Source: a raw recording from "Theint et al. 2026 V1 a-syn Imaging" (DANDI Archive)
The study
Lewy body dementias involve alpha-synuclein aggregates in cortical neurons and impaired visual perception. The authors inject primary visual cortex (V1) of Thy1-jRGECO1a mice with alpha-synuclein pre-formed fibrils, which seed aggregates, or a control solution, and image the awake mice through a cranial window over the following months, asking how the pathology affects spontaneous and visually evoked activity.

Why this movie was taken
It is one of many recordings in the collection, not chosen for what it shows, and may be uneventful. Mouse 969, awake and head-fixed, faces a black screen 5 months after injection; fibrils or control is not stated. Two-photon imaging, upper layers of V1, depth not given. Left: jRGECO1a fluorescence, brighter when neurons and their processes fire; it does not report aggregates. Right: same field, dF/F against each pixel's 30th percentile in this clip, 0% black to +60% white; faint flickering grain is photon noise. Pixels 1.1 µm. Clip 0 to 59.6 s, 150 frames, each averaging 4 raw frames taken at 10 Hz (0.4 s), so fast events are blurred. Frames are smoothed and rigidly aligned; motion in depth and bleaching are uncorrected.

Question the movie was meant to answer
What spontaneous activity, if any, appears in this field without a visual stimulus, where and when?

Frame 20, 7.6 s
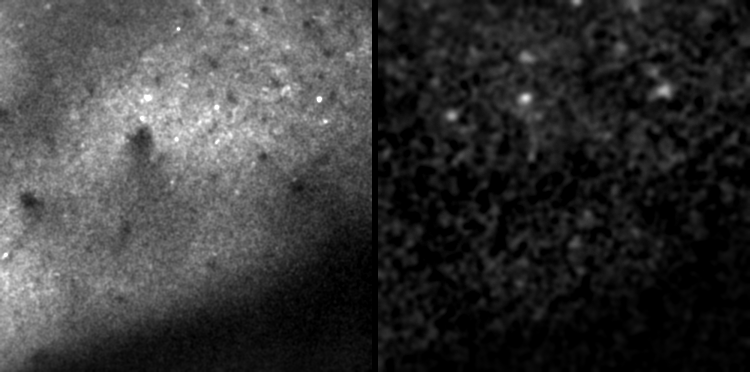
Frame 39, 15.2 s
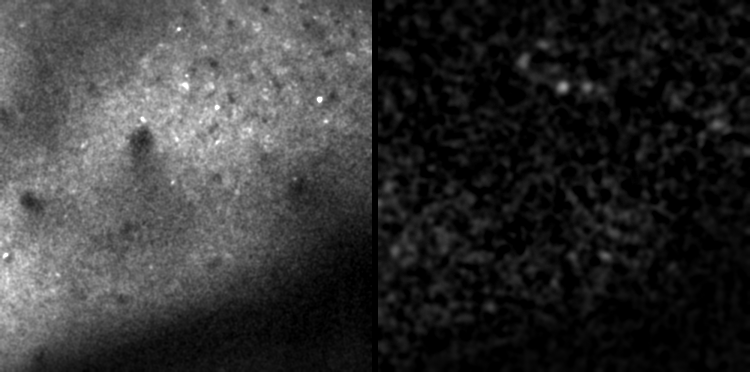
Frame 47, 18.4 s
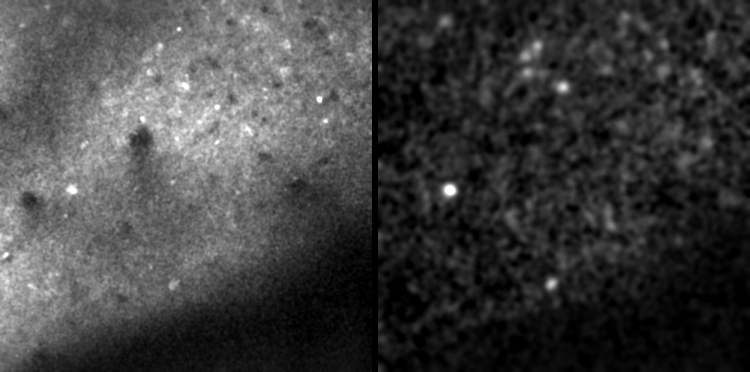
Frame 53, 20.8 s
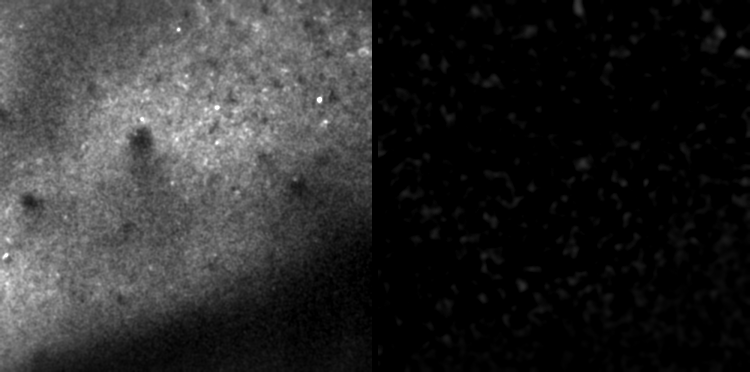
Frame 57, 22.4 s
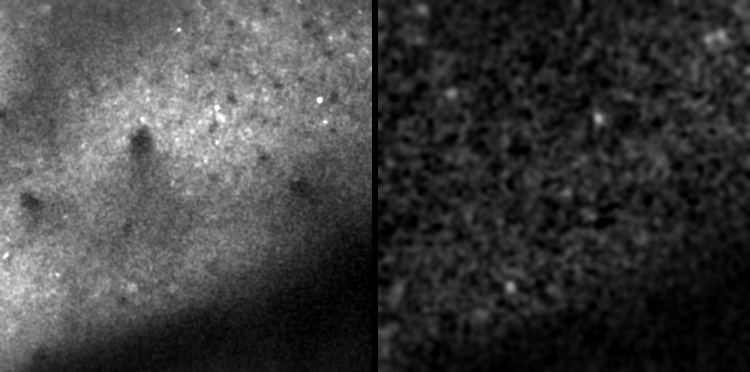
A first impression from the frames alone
A three-cell group re-forms with changing membership, including a partial event at 34.0–34.4 s not noted before. Seen: the notes report all three sites together at 5.6, 23.6 and 37.6–38.0 s. The contact sheets add a partial event: at 34.0 and 34.4 s the left site and the far-right site are both raised while the middle one is not. The far-right site also looks weakly raised at 35.6, 37.2 and 37.6 s, so the one-frame left-to-right lag noted at 38.0 s may be a difference in strength rather than a travelling sequence. Relative strength changes too: the left site is weakest at 23.6 s and strongest at 37.6 s. Established: local ensembles in V1 can reactivate spontaneously. Inference: shared input with variable recruitment fits better than a fixed chain.

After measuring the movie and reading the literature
Three nearby visual-cortex neurons repeatedly flash together
In one minute facing a black screen, three neuron-sized spots about 55 micrometres apart in one awake mouse's visual cortex brightened together three times, more often than chance predicts, and once the two outer spots brightened while the middle one responded weakly or not at all.

First, what could not be tested: onset order at the raw 10 Hz, behaviour, treatment, and the same cells in other recordings. One test went against part of the interpretation: outside the three full events, the two outer sites are not reliably coupled (p 0.008 to 0.15 by threshold).

Neurons in visual cortex are known to fire in small coordinated groups without visual input. Here three soma-sized sites about 55 µm apart rise together in three events, at 5.6, 23.6 and 37.6-38.0 s, by 36-69% at each site's strongest. In one further event, at 34.0-34.4 s, the outer two rise (z up to 7.2 and 4.4) while the middle averages 9%, about two noise SDs, against 48-57% in the full events. 'Weakly or not recruited' is therefore safer than 'absent'. The far-right flash lies on the same spot each time.

The coordination is unlikely to be coincidence. Among 66 blindly detected sites, the triple ranks first of 45,760 by mean correlation (field-wide p=0.01). At z>4 it alone has three exact joint events, which no surrogate matched (0 of 80, 0 of 60). It survives removal of any one event and regression on the rest of the population. The three sites ignore the 18.4-19.2 s population event. Against this, only one pair of the three exceeds the field-wide pair threshold, and at z>3.5 a second, scattered triple also reaches three events.

A travelling sequence is unlikely: correlations peak at zero lag, half-rise times nearly agree, and at 34 s the right site slightly leads. Each displayed frame averages four raw frames, so order within 0.4 s is invisible. Averaging and smoothing blur events and could make staggered firing look simultaneous, but cannot create three separated spots. The 60 s excerpt from 300 s leaves the recurrence rate unknown. Per-clip baselines were avoided by using the left panel. Motion and neuropil do not explain it, although frame 95 differs most from the median.

Shared input with unequal recruitment is my reading, at about 75%. The input is inferred, and much of the 'changing membership' is the left cell firing alone.

In other movies, triples beyond shift surrogates occurred in two of five, neither a clear isolated triple of distinct cells, and none in the same mouse at three months.

The source paper was inaccessible; the record does not mention this. The nearest opened paper, PMC8376248, already reports spontaneous ensembles in awake mouse visual cortex with partly changing membership. What is left is one ordinary example, saying nothing about synuclein.

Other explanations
1. Chance plus post-hoc choice, about 7%. Against: rank 1 of 45,760 triples, p=0.01 field-wide; surrogates 0 of 80 and 0 of 60. For: three events, one minute, and a second triple reaches three events at z>3.5.
2. Arousal, whisking or movement driving the population, about 8%. Against: with A, B and C removed, only 2, 3 and 6 other ROIs are active at frames 15, 60 and 95 (clip mean 2.6), all three sites correlate slightly negatively with the rest (-0.05 to -0.12), and none responds at the 18.4-19.2 s population event. For: 6 others are active at frame 95 (91st percentile). Behaviour was not recorded in the file. A movement signal reaching only these cells would count as shared input.
3. Neuropil, motion or focus artefact, under 2%. Against: flashes confined to about 6-9 px, sub-pixel shifts, ring-independent. For: frame 95 is the least similar to the median.
4. Processes of one neuron crossing the plane, about 5%. Against: A acts alone, C peaks without a clear B response, A and B look ring-like. For: B-C correlation is 0.73, B may be weakly raised at 34.4 s, and depth is not given.
5. Fixed left-to-right sequence, about 3%. Against: zero-lag peaks, matching half-rises, and C leading A at 34 s. For: the C peak at 38.0 s and lag-asymmetric AB and AC correlations, which A's own firing can explain.
6. Fibril-caused pattern: untestable, treatment not given.

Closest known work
Nearest, opened at passages: PMC8376248, Long-term stability of cortical ensembles, eLife 2021. Same: awake head-fixed mouse visual cortex, two-photon imaging, spontaneous coactive groups with some members kept and others lost. Differs: GCaMP6, layer 2/3, larger statistically defined ensembles, membership compared across sessions over days, no fibril model. What is left as new: only this example, with event-to-event rather than day-to-day variation; nothing of a new kind.
Opened at passages: PMC8643497, fibril-seeded mice, somatosensory cortex; pairwise correlations raised during whisking, not at rest. Differs: area, seeding site, no named local group.
Not opened, abstracts only: PMC9197391 (slice ensembles), PMC6262979 (assembly detection), PMC6181368 (Thy1-jRGECO1a mice).

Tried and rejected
Motion, duplicate frames, saturation, whole-field brightness. Neuropil: changed ring, no ring, smaller ROI. Chance: shifts, margin-preserving swaps, field-wide triple rank. Population drive: regression on other ROIs and tissue. Dependence on one event: leave-one-out. Travelling order. Registration to the 3-month field failed. Claim that A-C coupling at 34 s is significant alone: not adopted. The minimum-over-three-events map used events chosen for these sites, so their presence in it is no evidence; only the absence of other sites above its threshold informs.

